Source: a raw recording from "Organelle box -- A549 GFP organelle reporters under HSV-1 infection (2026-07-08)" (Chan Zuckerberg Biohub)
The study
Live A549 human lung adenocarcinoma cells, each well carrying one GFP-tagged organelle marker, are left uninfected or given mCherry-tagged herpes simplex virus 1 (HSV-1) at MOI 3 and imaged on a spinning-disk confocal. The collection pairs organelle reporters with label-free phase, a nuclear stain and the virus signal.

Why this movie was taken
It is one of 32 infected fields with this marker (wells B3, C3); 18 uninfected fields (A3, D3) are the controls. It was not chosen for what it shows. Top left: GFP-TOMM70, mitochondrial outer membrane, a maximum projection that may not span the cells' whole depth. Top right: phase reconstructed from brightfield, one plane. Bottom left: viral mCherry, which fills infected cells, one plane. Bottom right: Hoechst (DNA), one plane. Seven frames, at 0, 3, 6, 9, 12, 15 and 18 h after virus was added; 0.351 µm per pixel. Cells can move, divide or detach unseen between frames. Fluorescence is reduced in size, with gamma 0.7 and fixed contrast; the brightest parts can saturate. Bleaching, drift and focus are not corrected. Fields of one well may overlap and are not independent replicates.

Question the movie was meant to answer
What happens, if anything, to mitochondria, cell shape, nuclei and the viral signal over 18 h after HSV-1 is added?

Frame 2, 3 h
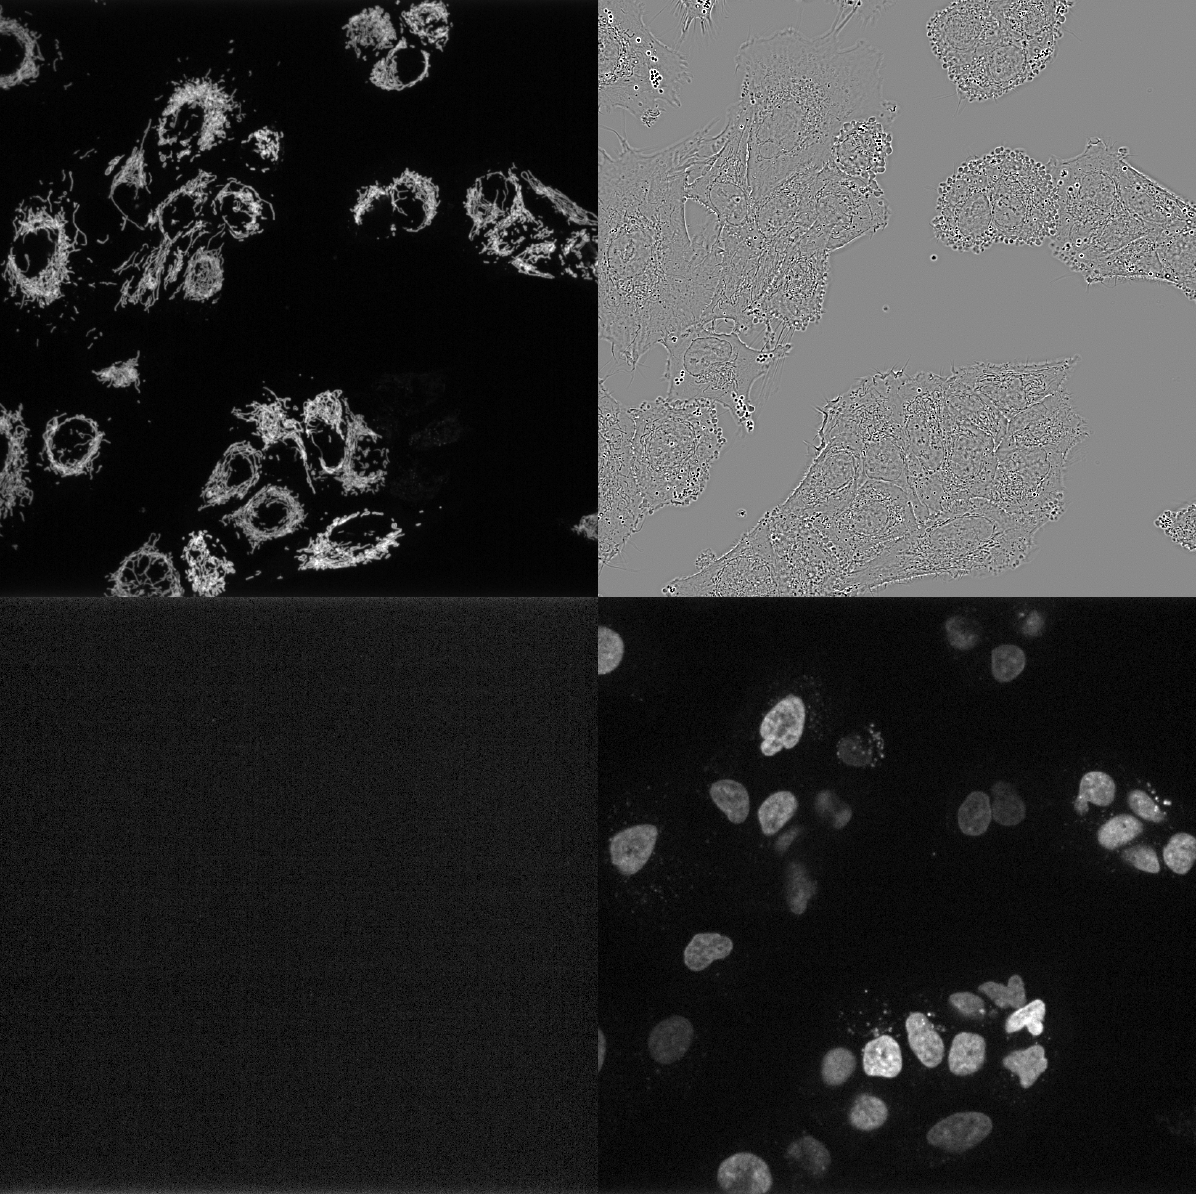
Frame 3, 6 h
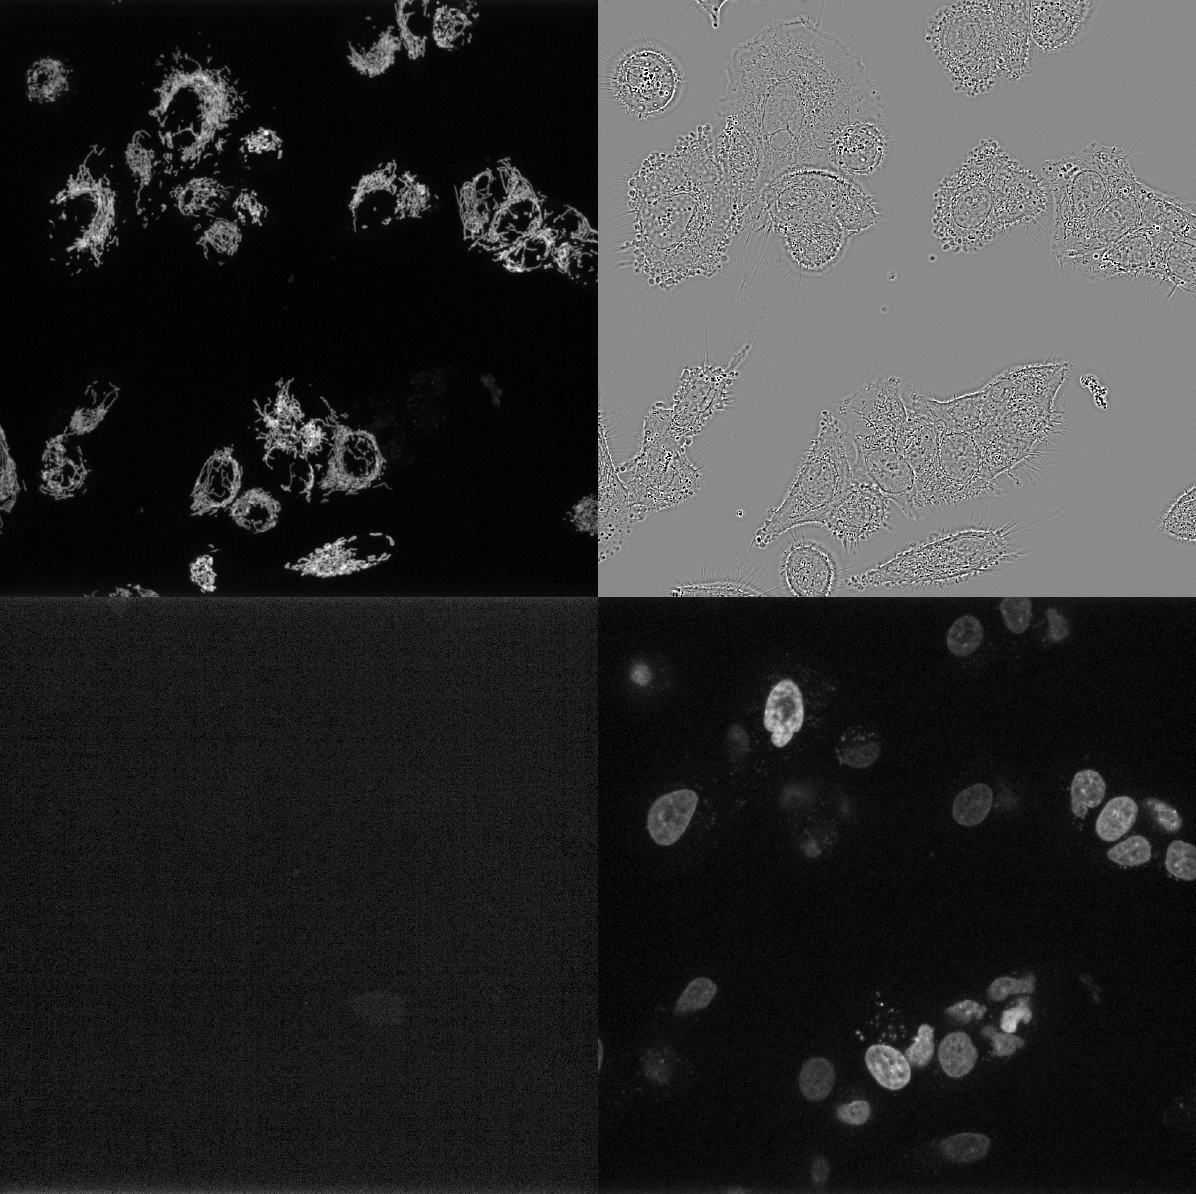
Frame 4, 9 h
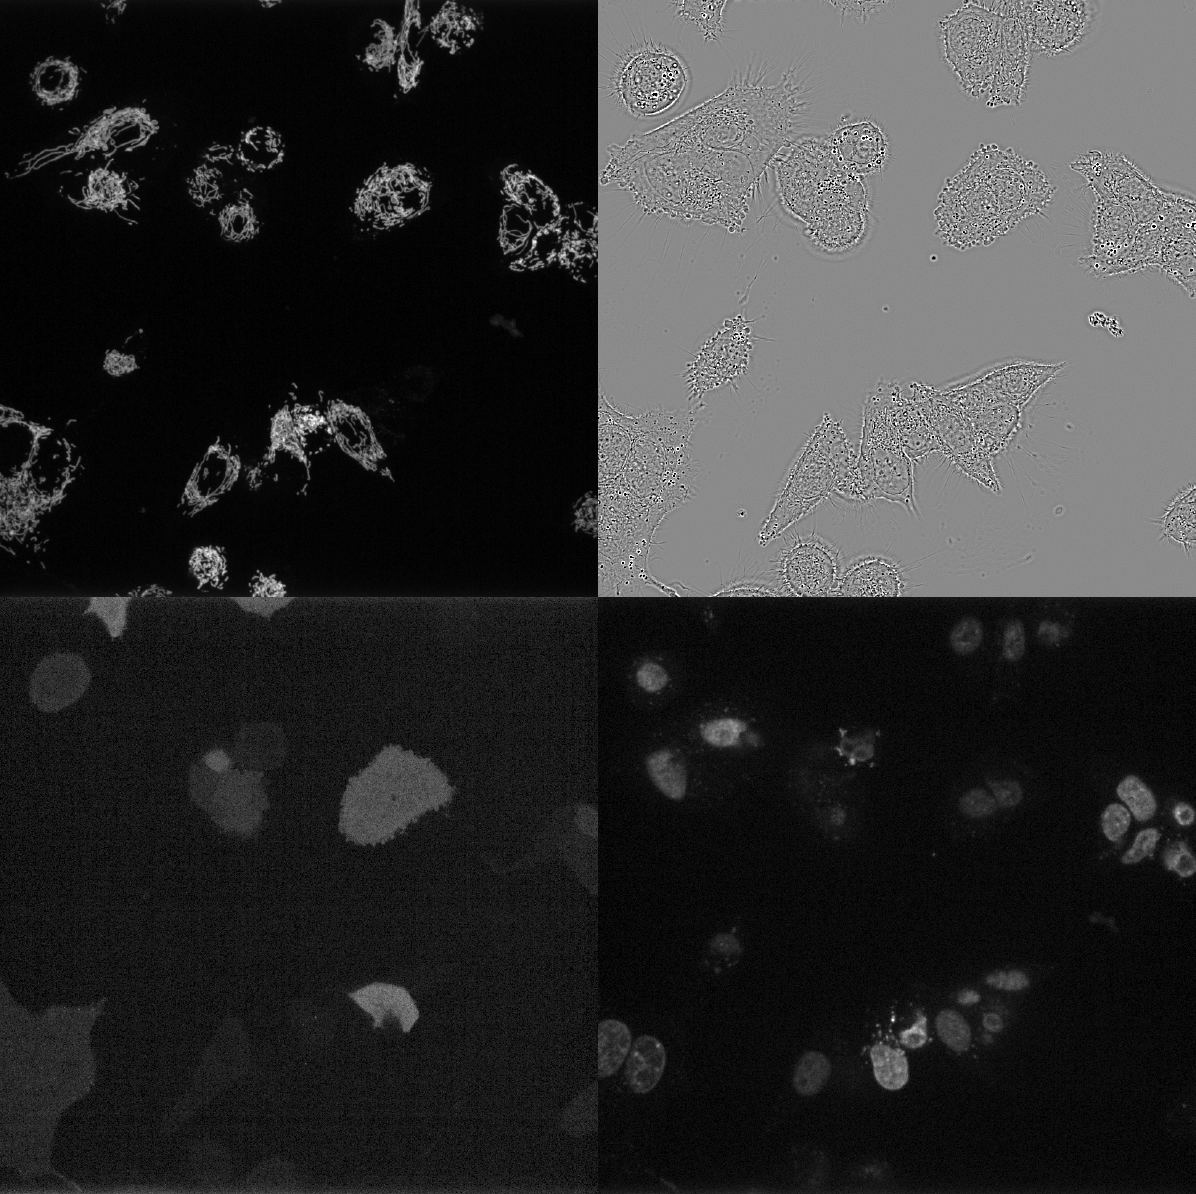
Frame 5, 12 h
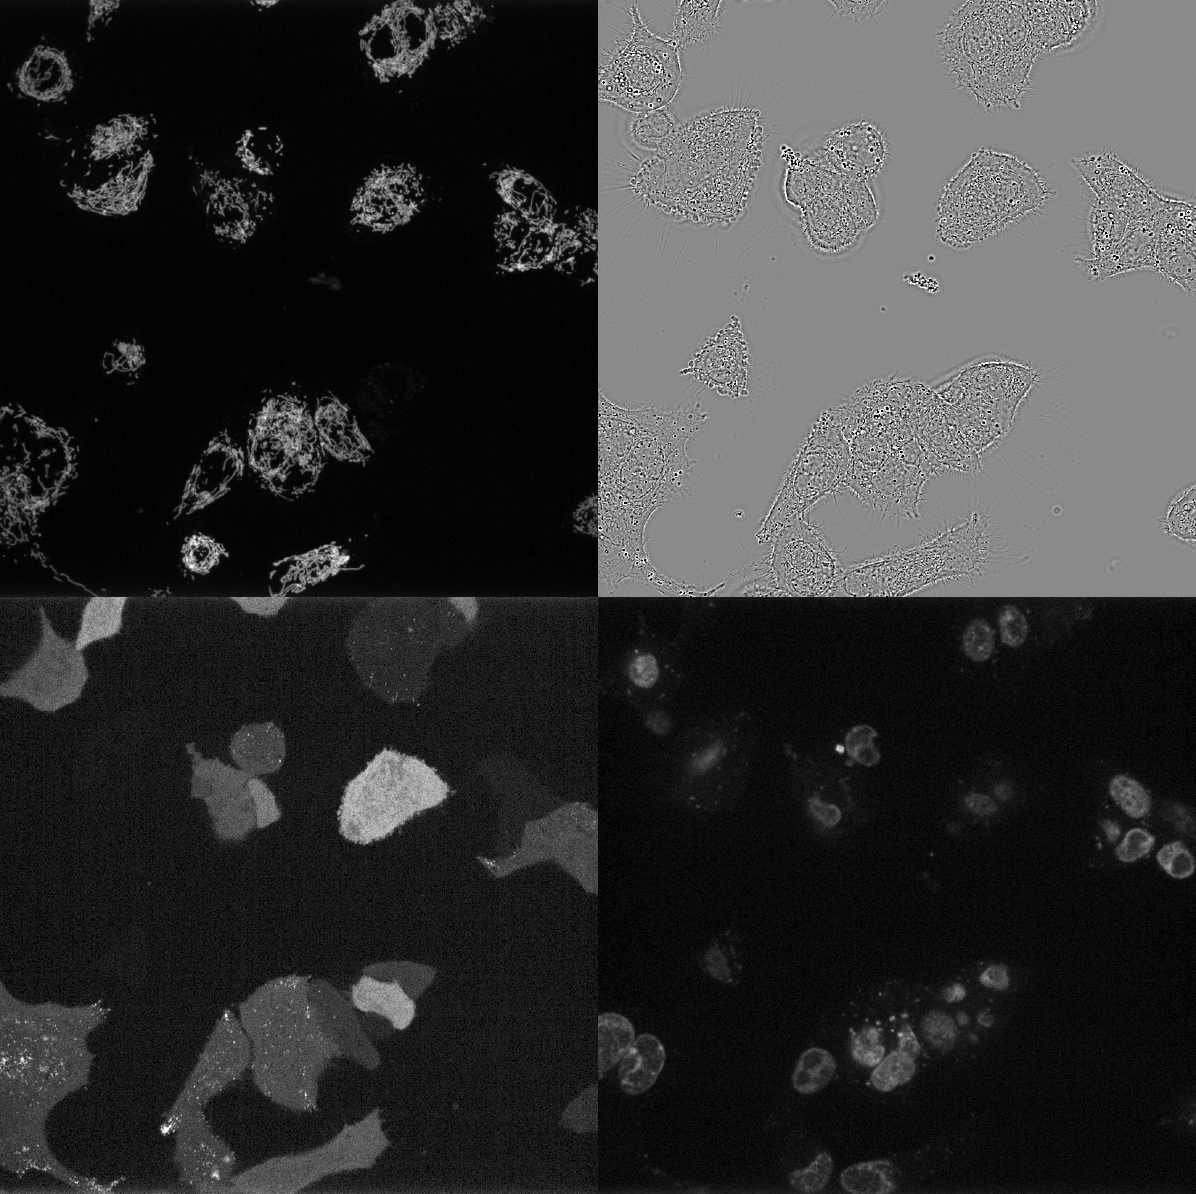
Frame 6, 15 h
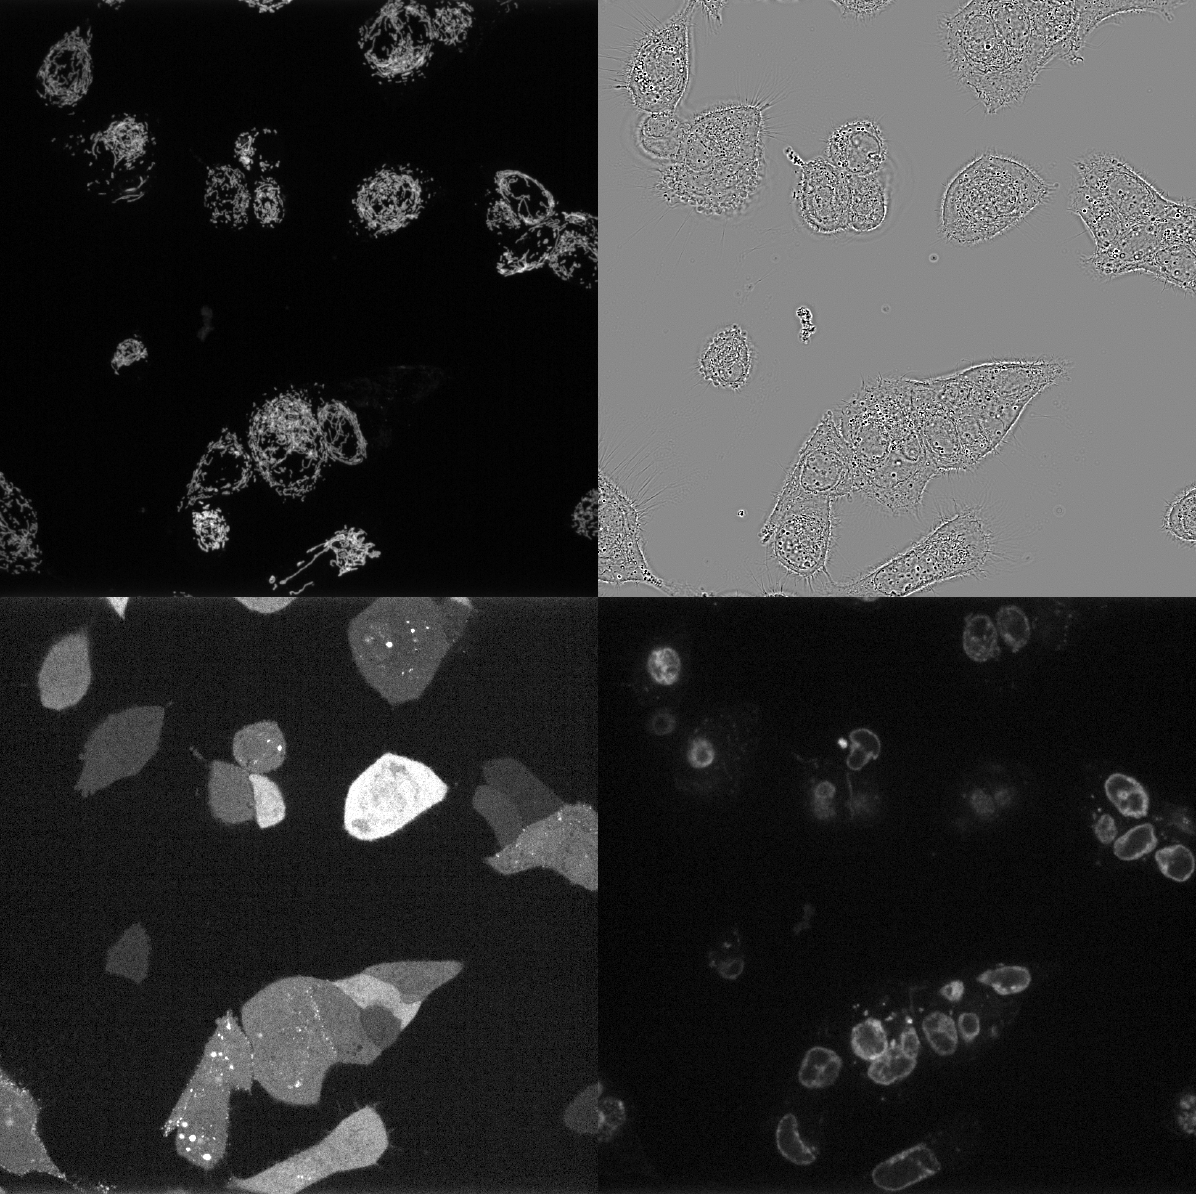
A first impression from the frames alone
Retraction is near-synchronous across the field, although mCherry onset is spread over about 9 h. Seen: many cells pull in their margins at 6 h, when only one cell is even faintly mCherry-positive. The large upper-left cells have lost their lamellae by 9 h, yet show no obvious mCherry until 15 h. Three uninfected fields kept spreading over these hours. Known: incoming tegument proteins and immediate-early products can affect host cells before a reporter is visible. Inference: retraction may be driven by entry, very early gene products or a shared paracrine or inoculum signal, rather than by the stage the reporter marks. If so, cell shape and reporter would run on separate clocks.

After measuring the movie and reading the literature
Some infected cells shrink before their viral signal shows
In four infected movies cells lost spread area between 3 and 9 hours after herpes simplex virus was added, in some cells before the fluorescent viral marker could be detected, while cells in two uninfected movies kept spreading.

Two limits come first. Frames 3 h apart cannot test synchrony inside an interval, and the experiments that would identify the cause (virus-free inoculum, UV-inactivated virus, expression blockers, an early-gene reporter) are not in this dataset. What follows is timing, not mechanism.

Cells on a dish normally hold their edges out as thin sheets. In the main field these edges were drawn in: cell area fell 24% from 3 to 6 h and 17% from 6 to 9 h, leaving retraction fibres and bare substrate. At 6 h, 22 of 26 nuclei had no detectable mCherry. Area fell from 3 to 9 h in all 4 infected movies opened and rose in both uninfected ones, across two wells of each kind.

Of 11 regions followed by hand, at least 3 had retracted by 6 h with mCherry at the null level, and 3 were retracted and still at null at 9 h. These late-lighting cells are the strongest case, and they come from one movie. From 6 to 9 h reporter-positive cells had less than their share of retreating edge in 4 of 4 fields. The corresponding 3 to 6 h figure, 87-98% beside dark cells, is mostly base rate, and C3_11 shows no deficit.

The first reader overstated two points. Retraction is spread over 3-9 h and some cells hardly retract, so near-synchrony is not shown. Reporter onset spans about 6 h, since the last cells are faintly positive at 12 h.

Several measurements favour a single clock. The two roundest main-field regions were already just above null at 6 h. Field-mean mCherry was raised at 6 h in C3_11 and B3_9. Some B3_9 cells were late both to retract and to light. Cell area and mCherry were uncorrelated across cells, which supports neither view strongly. The promoter is unstated.

Display could contribute: phase and mCherry are single planes, so thin or out-of-focus cells may lose edges or look dark, and rounding thickens cells and raises their signal. Gamma and 8-bit grey levels limit faint detection, although background near 25 grey levels argues against clipping. None of this explains the opposite area trend in controls.

The nearest opened paper placed HSV-1 cytopathic change in HeLa at 8-10 h with a GFP virus. Asynchronous reporter onset is known, early ICP0 and US3 effects on the cytoskeleton are known, and one study ties rounding to late translation. What remains is modest: in these A549 movies, some cells change shape before this reporter is detectable, so a dark cell is not necessarily an unaffected one. Separate clocks are possible but not established.

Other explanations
1. One clock, late or insensitive reporter (about 55%): each cell's own viral programme causes retraction and mCherry trails it. For: B3_9 large cells; roundest main-field cells faintly positive at 6 h; top-right cluster neither retracted nor lit at 9 h. Against: apparent lag differs, from 0-3 h in the lower island to 6-9 h in upper-left cell A; the mid doublet was among the brightest at 9 h with little retraction.
2. Inoculum, medium or paracrine effect on cells regardless of their own infection (about 20%). For: early and wide; area change from 0 to 3 h was -4, -1, +2% in three infected fields against +14, +8% in controls. Against: main field +10%; some cells do not retract. Test needed but impossible here: virus-free inoculum; mock treatment is not stated.
3. Separate entry/tegument or very early clock (about 15%). Test needed but impossible here: UV virus, cycloheximide, ICP4 reporter. Most loss comes after 3 h, not at entry.
4. Artefact or other cause (about 10%). A focus change could hide thin lamellae in one phase plane; thin, out-of-plane or weakly expressing cells could read as mCherry-negative. Against a pure artefact: retraction fibres and bare substrate, stable background, controls on the same schedule spreading and dividing.

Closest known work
Nearest opened: PMC6249643 (passages read), label-free holotomography of HeLa cells with HSV-1 carrying CMV-promoter GFP; CPE from 8-10 h. Same: live label-free CPE with a reporter virus. Differs: HSV frames resume at 8 h after 0 h; no order of retraction and reporter in the passages read. Left as new: a 3-9 h area loss in A549 with some cells retracting before detectable mCherry.
Others, passages read:
- PMC5671993: mCherry HSV-1 in Vero, MOI 5; onset differs by more than 3 h, mostly 100-300 min. No shape comparison in the passages.
- PMC2882321: ICP0 reaches the cytoplasm 2-4 h after release from block and dismantles microtubules; a candidate mechanism. No retraction passage found.
- PMC13431605: US3-linked F-actin up 47% at 6 h, down 46% at 12 h, flow cytometry. No spread-area timing in the passages.
- PMC10317221: VP22-null virus makes fibroblasts GFP-positive at 20 h without rounding; rescued late translation restores CPE. Separates reporter and rounding in the opposite order and argues against purely early CPE.
- PMC10374626: fixed-cell HSV-1 heterogeneity; a smaller, rounder subpopulation has high viral expression, which favours one clock.

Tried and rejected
- First texture mask included halos and fibres; replaced by a tighter mask at three thresholds.
- Area per nucleus by Voronoi: reporter-negative infected 628 v uninfected 729 µm² at 6 h, but the two controls differ (905 v 665) and C3_11 (685) and C3_3 (639) resemble D3_8; not used as evidence. Per-cell area-reporter correlation in infected fields absent (rho -0.12 at 6 h, -0.10 at 9 h).
- Positive-minus-negative territory at 6 h p=0.07, at 9 h p=0.18: inconclusive.
- The 0.9 cut-off called 9 infected-field nuclei and 5 nuclei of one control positive at 3 h, so faint 3-6 h positives are not trusted; 1.8 was used for boundaries.
- Global phase correlation failed as a drift test.
- Not done: full tracking, the other 28 infected and 16 control fields. Not possible: drug, UV-virus or virus-free inoculum tests.

